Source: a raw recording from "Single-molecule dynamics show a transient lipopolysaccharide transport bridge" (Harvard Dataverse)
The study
The authors label one subunit at a time (LptA, B, C, D or E) of the machine that carries LPS from the inner to the outer membrane of bacteria (inferred to be live Escherichia coli), and film single molecules. Some recordings are for tracking, others for spot lifetimes; some other cells are treated.

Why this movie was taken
It is one of many lifetime recordings, here of untreated cells with no stimulus. Grey shows fluorescently labelled LptB, the cytoplasmic ATPase of the inner-membrane complex (tag and dye unknown). TIRF lights only the cell side next to the coverslip; cell outlines are not shown. 150 frames, 0.50 s apart, cover 0 to 74.8 s of a 200 s recording. The field is a spot-rich 30.7 µm square at 0.080 µm per pixel (enlarged 2x), lightly smoothed, with a static background subtracted and fixed contrast; the brightest objects saturate. There is no bleach or drift correction. Spots are diffraction-limited, may vanish by bleaching, blinking or leaving the lit zone, and some may be dye stuck to the glass. Brightness and spot counts cannot be compared between movies.

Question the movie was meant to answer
How long do individual LptB spots stay visible in untreated cells, and do they stay in place or move?

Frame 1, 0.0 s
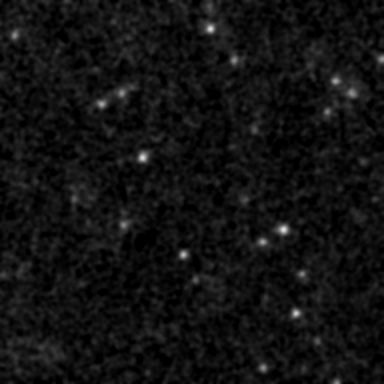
LptB is the ATP-burning motor of the LPS export machine. In other work, an LptB dimer sits under the inner membrane, gripping LptF and LptG; its ATPase cycle extracts LPS from the membrane and pushes it through LptC and a periplasmic bridge of LptA to LptD and LptE in the outer membrane. LptB has no membrane span of its own, so its position largely reports its partners. A complex joined to the outer membrane should be nearly immobile, whereas an unbridged one should wander in the inner membrane and blur or jump between frames. The recording asks how long individual LptB molecules stay put in unperturbed cells, with dye bleaching and blinking limiting what disappearance can mean.

At the start, about twenty LptB spots stand out as compact points, so those molecules probably moved little during the exposure, although one frame cannot show whether they are held. Several lie one to two micrometres apart, close enough to share a cell, but no outlines confirm this. Dimmer spots and hazy patches could be LptB that is moving or deeper in the evanescent field, or residual cell background. The brightest spots may carry more than one dye, as a dimer could, and isolated ones might be dye on the glass.

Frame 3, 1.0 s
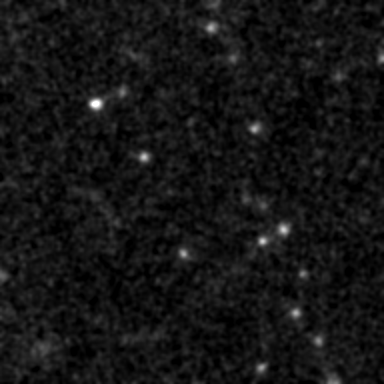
LptB is already sorting into held and short-lived molecules. About ten spots, including the close pair and several isolated ones, stay compact and within roughly 0.1 µm over a second. An LptB complex free in the inner membrane would probably wander further, so these fit complexes tethered to the outer membrane through LptA, although dye on the glass would look the same.

Others were lost quickly: two of three clustered LptB spots vanish within half a second and the third fades, while two more elsewhere fade out by 1 s. One leaves only a faint haze at 0.5 s, which could be LptB released into diffusion, but bleaching or blinking is equally possible.

One LptB spot shifts about 0.4 µm, mostly in the first half second, where it looks elongated, then brightens into a compact point. It may have been captured after moving, or a second labelled LptB may have joined or replaced it. Two other dim spots brighten in place, consistent with blinking or deeper-to-shallower movement as well as arrival.

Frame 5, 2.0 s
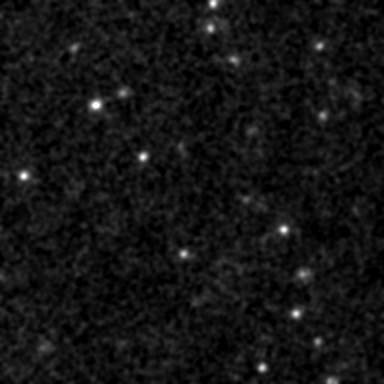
LptB spots are turning over locally while most of the held population stays put. About ten remain within roughly 0.1 µm across this second, including the brightest one, as expected if their transporters are anchored by outer-membrane bridges.

One member of the close pair dims by 1.5 s and is gone at 2.0 s, while its partner about 2 µm away stays bright and still. That argues against a general focus shift and shows that an initially stationary LptB spot can still be short-lived. Another isolated spot fades nearly in place over the same second; LptB could be letting go of its partners, but bleaching, blinking or movement deeper into the cell could look alike.

Meanwhile, a compact LptB spot appears between 1.5 and 2.0 s where none stood out before. It may be a diffusing complex becoming captured, though a dye recovering from a dark state is equally possible. Two other sites, hazy or faint at 1.0 s, sharpen and brighten by 2.0 s, which fits mobile LptB slowing down but does not prove it.

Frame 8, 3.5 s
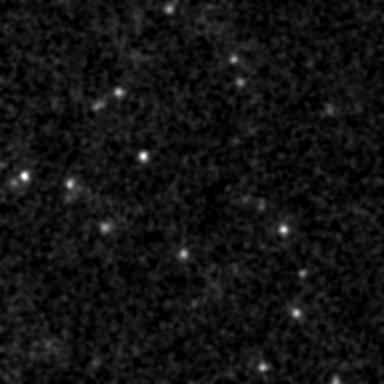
LptB's held population persists while other molecules exchange between compact and mobile-looking states. Seven spots stay within roughly 0.1 µm through 3.5 s, as expected for complexes bridged to the outer membrane or for dye on the glass.

The brightest LptB spot stays intact until 2.5 s, then dims and stretches by 3.0 s, leaving only a faint smear at 3.5 s. Its multiple dyes, if it had them, may have been lost one after another, but bleaching alone would not explain the stretching, so a complex probably moved or a second LptB overlapped it. A dim LptB about 2 µm away sharpens at 3.5 s, too far off to be called the same molecule.

Two new LptB spots sharpen at 3.0 s from haze seen at 2.5 s, compatible with capture of diffusing complexes. Another shifts about 0.6 µm over 1.5 s and blurs, suggesting loose or lost anchoring. Several others disappear, two of them fading nearly in place, where bleaching or blinking remains as likely as release.

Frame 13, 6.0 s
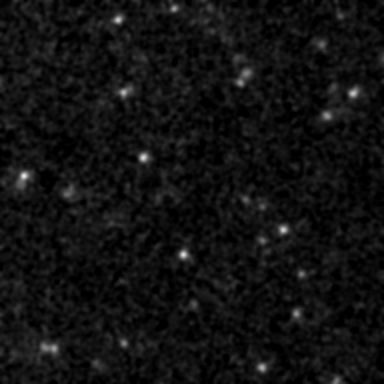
LptB's held population persists while a second population keeps wandering and stopping beside it. Eight spots stay within about 0.1 µm for another 2.5 s, including the bright one whose neighbour comes and goes. There, a faint LptB less than 1 µm away is lost by 4.0 s, and one resolves about 0.6 µm away at 5.5 s, then blurs. This contrast argues against drift and fits a bridged transporter with an unbridged LptB passing close by.

One spot loosens into haze at 4.0 s, then sharpens about 1 µm away at 4.5 s and blurs again, probably a mobile complex pausing briefly, though two LptB trading brightness would look alike.

Two LptB spots arrive at 4.5 to 5.0 s and hold position through 6.0 s, as capture would predict; bleaching cannot make new spots, but dye recovery can. Another dims at 5.0 s and returns nearby, so a one-frame dip need not mean release. One vanishes within half a second, consistent with single-step bleaching or detachment.

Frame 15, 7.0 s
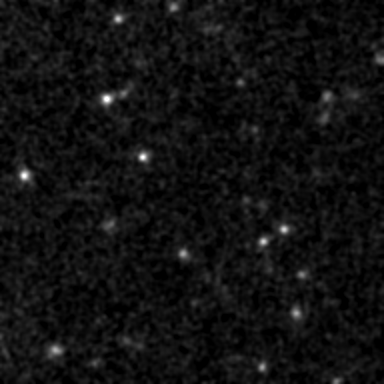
LptB keeps exchanging between wandering and stopped states beside a largely unchanged held population. The clearest case is a compact LptB that at 6.5 s spreads into a two-part streak, then at 7.0 s a bright, tight spot stands about 1.5 µm from the original position. A mobile complex probably slid along the inner membrane and was captured, as by an outer-membrane bridge. However, a faint remnant persists at the first site, so a second LptB arriving there is just as plausible.

About nine spots, including the one whose close neighbour has now gone, hold within roughly 0.1 µm. One dim LptB brightens in place beside a steady partner, fitting arrival or dye recovery.

Elsewhere, three LptB spots within about 3 µm change differently: one fades to haze, another brightens then smears, and a third shifts about 0.6 µm and sharpens. This independence again argues against drift or defocus. Two close spots also become one, through loss or movement; their merging does not show that they bound each other.

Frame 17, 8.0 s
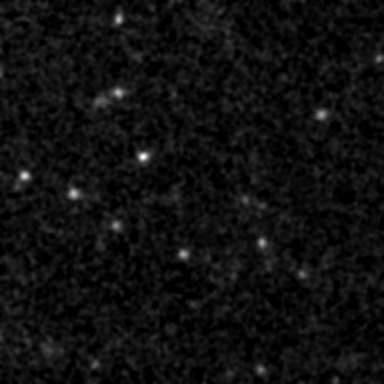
LptB's stops can be brief. The bright LptB that tightened at 7.0 s stretches and dims by 7.5 s, and at 8.0 s a compact spot stands about 1.1 µm back toward the earlier site, with haze where it had been. The capture proposed earlier now looks more like a short pause, unless two LptB are trading brightness.

The close pair, about 1.9 µm apart, nearly vanishes at 7.5 s. One member then returns within about 0.15 µm and the other does not. Blinking explains the return best, though a shared cell briefly lifting from the lit zone could dim both; a steady spot nearby rules out general defocus.

A compact LptB appears at 8.0 s where only faint, shifting signal preceded it, and another moves about 0.4 µm and sharpens, both as expected if mobile complexes slow. One LptB smears into haze, suggesting mobility, and three others disappear, by bleaching, blinking or release. About seven remain within roughly 0.1 µm, consistent with bridging or glass-stuck dye.

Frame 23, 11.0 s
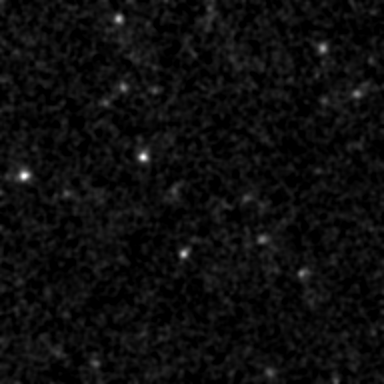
LptB's mobile molecules stop for very different lengths of time. The molecule that had paused twice dims and shifts about 0.6 µm by 9.0 s, then a compact spot stays within roughly 0.1 µm through 11.0 s. Two fainter LptB spots resolve on either side from 9.5 s and also hold. Longer-lived capture by an outer-membrane bridge fits, though dye recovery or replacement by another LptB is possible.

Elsewhere, LptB haze condenses at 9.0 to 9.5 s into a bright point, then returns to haze by 10.0 s. This looks like a brief stop followed by release rather than bleaching alone. Two more LptB spots appear and persist, one sharpening after a shift of about 0.5 µm.

Five LptB spots remain within about 0.1 µm, one while a neighbour 0.9 µm away resolves and is lost, which again fits anchoring. One long-visible LptB dims sharply between 10.5 and 11.0 s, and another fades almost in place over about 1.5 s; either may be bleaching or detachment.

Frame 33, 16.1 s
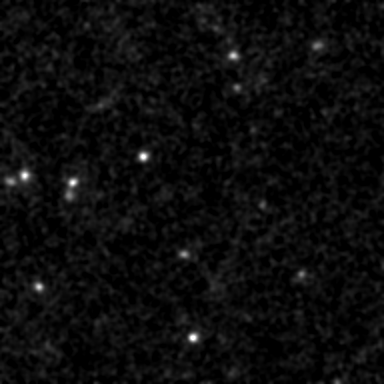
LptB's longest-held molecules persist while new ones settle. Four spots remain within roughly 0.1 µm from 11.0 to 16.1 s, as expected if the outer-membrane bridge anchors them, though glass-stuck dye is not excluded. A fifth stays put through 15.1 s but is gone at 16.1 s, a late loss that fits bleaching or detachment.

The clearest arrival is dim at 13.6 s, bright by 14.6 s and stationary thereafter. It could be a diffusing complex captured partway through an exposure, but a second dye joining or a dye recovering would look similar. Another compact LptB appears between 15.1 and 16.1 s.

Two LptB spots about 1 µm apart both vanish at 12.6 s and return by 13.6 s. The lower one drops out again and reappears within about 0.1 µm, favouring blinking over repeated capture; its partner ends about 0.4 µm away.

Elsewhere, a trio of LptB spots fades by 13.6 s and an elongated smear lies there at 15.1 to 16.1 s, suggesting mobile LptB and limited stops.

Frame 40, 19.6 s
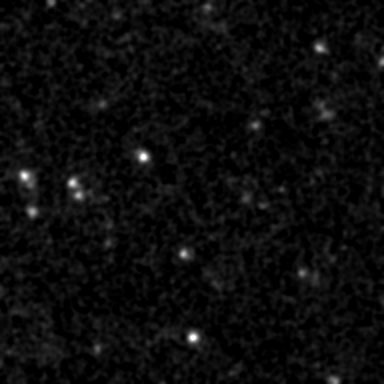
LptB keeps wandering beside held LptB. Next to one steady spot, a second LptB blurs toward it at 17.1 s, lies on its other side by 18.1 s, and sharpens at 19.1 s about 0.7 µm from where it began. The steady neighbour stays within about 0.1 µm, ruling out drift. An unbridged complex probably slid past an anchored one, though one LptB disappearing as another arrived could look similar.

Five other LptB spots stay within about 0.1 µm, consistent with bridging or glass-stuck dye. Another blurs at 18.6 s and sharpens by 19.1 s nearby, suggesting looser anchoring.

One stationary LptB stays bright through 17.1 s, leaves a faint trace at 18.1 s and is then gone, and two others 2.6 µm apart are also lost by 18.1 s; bleaching or release fits. A compact LptB appears at 19.1 s and holds for half a second, whereas another appears at 18.1 to 18.6 s, then fades to haze: probably a brief stop.

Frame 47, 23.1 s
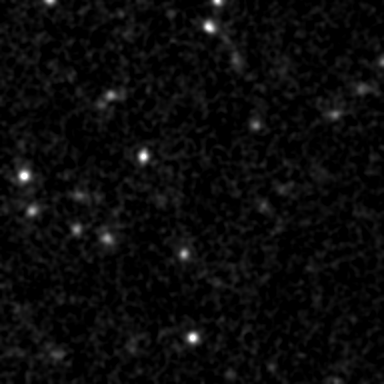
LptB's held molecules outlast the traffic around them: six spots stay within roughly 0.1 µm from 19.6 to 23.1 s, as expected for bridged complexes or glass-stuck dye. One of these LptB spots drops abruptly to about a third of its brightness at 21.6 s and climbs back in place over the next second, which favours blinking, perhaps of one dye among several, over release and recapture.

Beside another held LptB, a second shifts around it, resolves about 0.7 µm away at 20.6 s and fades by 23.1 s, probably an unbridged complex passing. In a pair about 1 µm apart, one LptB drops out into haze and returns at the same place at 22.1 s; its partner is then lost, and only a faint trace remains by 23.1 s. Two LptB spots sharpen nearby at 23.1 s from haze or dim signal already there, as slowing or capture would predict.

Elsewhere, a compact LptB present at 22.1 s persists. It may have slid about 1.8 µm from a spot seen at 21.1 s, though a separate arrival is equally plausible. Another LptB dims and stretches before fading, suggesting loosened anchoring.

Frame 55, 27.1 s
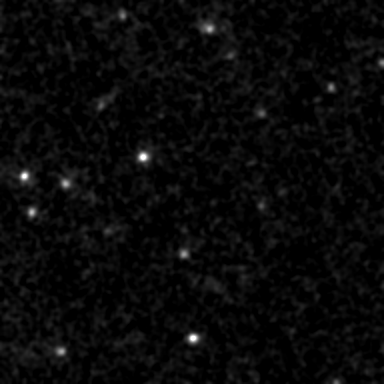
LptB passes close to held transporters without displacing them. Next to one bright, steady LptB, a second appears about 1 µm away by 24.6 s, is still there at 25.1 s, fades to haze by 25.6 s and is gone by 26.6 s. This resembles an unbridged complex stopping briefly before moving on, although blinking or bleaching could end the visit. Another LptB resolves about 0.9 µm from a held one as that spot dims, then disappears by 26.6 s; two overlapping LptB may have separated.

Six LptB spots stay within about 0.1 µm through 27.1 s, consistent with outer-membrane anchoring or glass-stuck dye.

Elsewhere, one of two LptB spots 2.5 µm apart is lost by 23.6 s, while the remaining signal stretches, shifts and fades, so its anchoring was probably weak. Settling also continues: one LptB, faint from 25.1 s, brightens almost in place by 27.1 s, and a smear condenses into a compact spot, as capture or slowing would predict.

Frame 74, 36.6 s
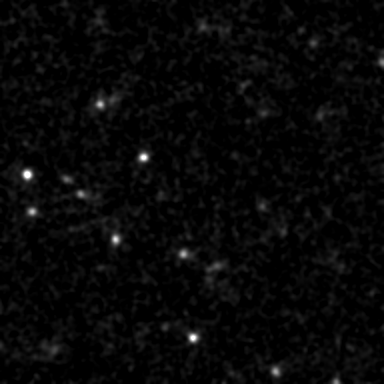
LptB's long-held spots outlast repeated turnover nearby: at least four stay within roughly 0.1 µm for another 9.5 s, as expected if outer-membrane bridges anchor them or the dye is on glass. One dims for a single frame at 32.1 s and is bright again in place by 32.6 s, which fits blinking, perhaps of one dye among several.

One bright "held" LptB brightens and elongates at 30.1 s, then settles about 0.25 µm away. A second LptB probably arrived and outlasted the first, so a persistent spot need not be one persistent molecule.

A compact LptB is bright by 34.6 s near shifting haze and holds through 36.6 s, compatible with capture, while two dimmer neighbours are lost. The clearest loss is a bright LptB that holds from about 29.6 to 35.1 s and gives way at 35.6 s to diffuse signal around the same place, which favours release into the inner membrane over bleaching alone. Another LptB about 3 µm away, held since about 22 s, fades over the same second. Elsewhere, LptB alternates between haze and compact spots, suggesting repeated brief stops or several molecules visiting one region.

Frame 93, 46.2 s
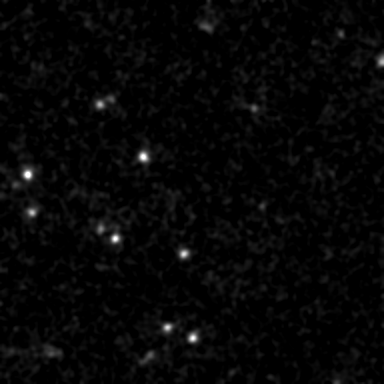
LptB's anchored molecules keep their positions while unanchored ones pass beside them: seven spots stay within roughly 0.1 µm through 46.2 s. One falls below half brightness at 37.7 s, is still dim at 38.2 s and is fully bright again in place by 38.7 s, again favouring dye blinking over release and recapture.

Beside one held LptB, a second signal lies about 2.5 µm away at 38.2 s, 0.9 µm at 41.2 s, faint at 43.2 s, then 1.1 to 1.4 µm away. This is probably an unbridged complex roaming the inner membrane of the same cell, though several LptB visiting in turn would look alike.

Stops again differ in length. One LptB, faint at 36.6 s, is bright by 38.2 s and holds through 46.2 s, as expected if a bridge captured it. Another appears by 41.2 s, holds through 43.2 s and is gone by 44.7 s; a third is compact at 44.7 s but smeared by 46.2 s, favouring resumed movement over bleaching. One previously steady spot is lost by 39.7 s, through release or bleaching.

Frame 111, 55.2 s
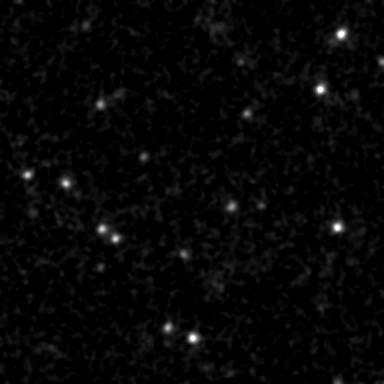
LptB at three held sites loses signal without leaving. One spot dims by 46.7 s, and another drops within half a second, at 49.2 s, to about a third of its brightness. That is close to the level to which the same spot dipped briefly at 21.6 s, as if one emitter that had blinked now goes dark while a second stays. A third fades more gradually from about 52 s, as sequential dye loss or movement deeper would allow. All three keep a faint remnant in place through 55.2 s. Loss of one dye among several, as an LptB dimer could carry, fits better than release of the whole complex, although departure of an overlapping LptB would look similar. Six other spots stay within about 0.1 µm.

The probable roamer noted earlier continues: LptB is lost from view at 47.7 s, then lies 2.5 to 3.0 µm from its held neighbour between 49.2 and 52.2 s, and blurs at 1.3 µm by 53.7 s before sharpening there. Another LptB shifts around a second held spot at 0.8 to 1.1 µm, then is gone by 55.2 s. Both fit unbridged complexes, or successive visitors.

New stops form too: one LptB is bright by 47.7 s and holds, another holds from 53.7 s, and two more appear by 55.2 s, through capture or dye recovery.

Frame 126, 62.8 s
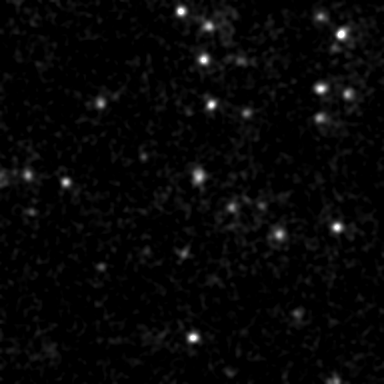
LptB's visible population gains several new stops while its held molecules mostly stay put. Four compact spots appear between 61.2 and 62.8 s, the farthest about 15 µm apart. They probably lie in different cells, while nine established spots remain within roughly 0.1 µm and do not brighten together, so a general focus or lighting change is unlikely. Independent captures of roaming LptB, or dyes recovering, fit better; how long these stops last is not yet known.

One established LptB, in place since about 38 s, loosens instead: it dims and blurs from 59.7 s, sharpens about 0.3 µm away at 61.7 s and is gone by 62.8 s, beside a bright LptB that never moves. Release from its anchor explains this better than bleaching alone.

Around one bright held LptB, a second stands 2.3 µm away at 57.7 s, is lost by 59.2 s and returns nearby at 62.8 s, while another settles on a different side from 60.2 s. Blinking or repeat visits would explain the first; capture fits the second.

A dim held LptB brightens in place by 56.2 s and dims by 62.8 s, probably one dye switching among several. A close pair loses one LptB by 56.2 s and the other after 61.2 s, so bleaching or release acted on them separately.

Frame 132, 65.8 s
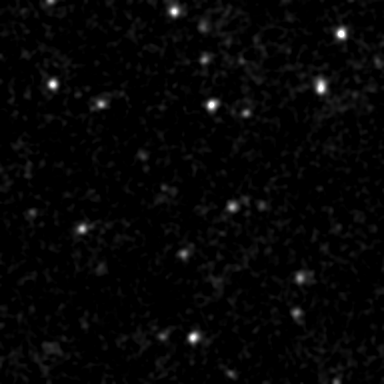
LptB is lost from several established sites within about a second while at least seven spots stay within about 0.1 µm. The most telling loss is at a site that had kept a bright LptB since 2.0 s: the signal brightens about 0.4 µm off its place at 64.3 s, lies farther off at 64.8 s and is nearly gone at 65.3 s. The complex probably came loose, or a passing LptB lit the site briefly as its own dye was lost. Two other fixed LptB dim at 64.3 s and are gone by 64.8 s, through bleaching or release; a newer one dims from 64.8 s but keeps a remnant in place, suggesting dye loss from a complex that stayed anchored.

A bright LptB, fixed through 64.8 s, dims at 65.3 s and stands compact about 0.6 µm away at 65.8 s. It probably slipped its anchor and stopped again, though replacement is possible.

Around the bright held LptB with two visitors, the one that settled from 60.2 s slides about 0.7 µm between 63.8 and 64.8 s and is gone at 65.3 s, so its anchoring was loose or lost. The other keeps its place through 64.3 s, then fades. The held spot stretches at 65.8 s, perhaps as another LptB overlaps it.

Three isolated LptB spots emerge at 65.3 s and strengthen or persist at 65.8 s, compatible with capture or dye recovery.

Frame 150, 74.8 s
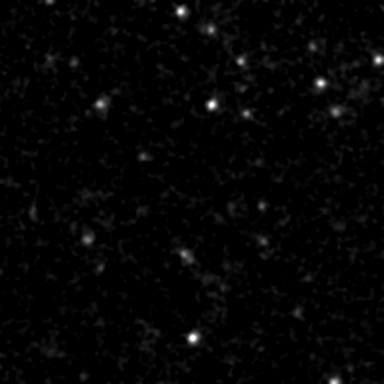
LptB ends this excerpt still divided between held and transient molecules. At least six spots remain within roughly 0.1 µm, consistent with outer-membrane bridging or glass-stuck dye. Two bright LptB spots stay fixed until they are lost, one by 68.3 s and the other by 71.3 s, each after at most one partly dimmed frame, as abrupt bleaching or rapid release would predict.

The bright held site that had stretched proves to hold two LptB positions about 0.5 µm apart. By 66.3 s the original position has lost most of its signal while the newer one stays lit; the original brightens strongly again from 70.8 to 72.8 s, making the spot long and very bright, and the newer one is the point left at 74.8 s. The return to the same place fits blinking at an anchored complex beside a second stationary one, though repeat occupancy is possible; a brief pass by a roamer does not explain it.

One LptB region condenses from haze at 70.3 s into a bright spot that holds from 71.8 to 73.3 s and is gone by 74.8 s, probably a short capture. Another LptB signal repeatedly disappears and returns at positions up to about 1.4 µm apart, too scattered for blinking alone, so a roaming complex or successive visitors fit better.

Three other LptB spots, faint at 65.8 s, strengthen by 67.3 to 68.8 s and persist or recur in place, through capture or dye recovery. Visibility therefore bounds, rather than directly measures, how long bridges last.

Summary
LptB is the cytoplasmic ATPase that, in other work, powers LPS extraction from the inner membrane into a LptC-LptA-LptD bridge [PMC8727689]. A complex bridged to the outer membrane should be held, and an unbridged one should wander. Untreated cells show both behaviours throughout. About ten LptB spots stayed within roughly 0.1 µm over the first seconds, and at least six did so in the last interval (65.8 to 74.8 s). Two sites remained occupied from 0 to 74.8 s, ending dimmer or elongated, and another stayed bright from 14.1 to 74.8 s.

Other LptB blurred, shifted or stopped briefly, as at 6.5 to 8.0 s and 9.0 to 10.0 s. A probable roamer stayed within about 3 µm of one held spot from 38.2 to 53.7 s. Some held LptB loosened before being lost, as at 35.6, 59.7 to 62.8 and 64.3 to 65.3 s. New compact spots kept appearing, including four between 61.2 and 62.8 s. Spots changed independently, which argues against drift or defocus.

The diffuse signal fell to about a quarter, probably as unresolved label and cell autofluorescence bleached, so late haze is harder to see. Bright compact spots did not decline with it (about eight per frame in the first 7 s, eleven near 60 to 67 s): new appearances made up for losses. Background also fell without a lasting loss of compact spots in two other untreated LptB recordings, so this is not a response to any stimulus.

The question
The movie answers this partly. LptB does both: many spots stay in place, while others move or stop only briefly. About half of the compact spots still had one within about 0.16 µm of the same place 5 s later, and about 30% after 25 s, against well under 1% for displaced positions. Two other untreated LptB recordings gave about half and about a quarter. Visible lifetimes range from about half a second (losses by 0.5 s) to tens of seconds; two sites span all 74.8 s, and some may last beyond this excerpt. Movement is supported at 17.1 to 19.1 s, when one LptB apparently passed a steady neighbour, although replacement is possible.

These are lifetimes of visibility at a site, not of bridges. Bleaching, blinking, replacement and glass-stuck dye are unresolved. One "persistent" spot changed position by 0.25 µm at 30.1 s, and another by 0.5 µm near 66 s, so site occupancy can outlast a single molecule.

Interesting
1. LptB signal reappears at an earlier site. One spot present from 0 to 7.5 s stayed dark for about 50 s, then lit within about 0.15 µm of the same place from 57.2 s almost to the end. A second early site regained only a dim signal in the last frame. This could mark a lasting outer-membrane docking site, or a long dye dark state. Confidence: high for the first recurrence, low for the second and for docking. Test: co-image LptD with LptB carrying a non-blinking dye.

2. Some held LptB loses brightness but leaves a remnant in place (46.7, 49.2 and 52 to 55 s). One of these spots had dipped to nearly the same level at 21.6 s and recovered, and dipped again at 32.1 and 37.7 s. This fits two or more emitters at one site, one of them blinking and then lost, as an LptB dimer could carry, or an overlapping molecule. Saturation hides the true step size. Confidence: moderate. Test: count bleaching steps in unsaturated recordings, with a known monomer control.

3. Some LptB stops seem to last only about a second before signal spreads again (9.0 to 10.0 s). These could be failed or short-lived bridges, or chance pauses. Confidence: low to moderate. Test: track faster in LptA-depleted cells; bridging predicts fewer stops.

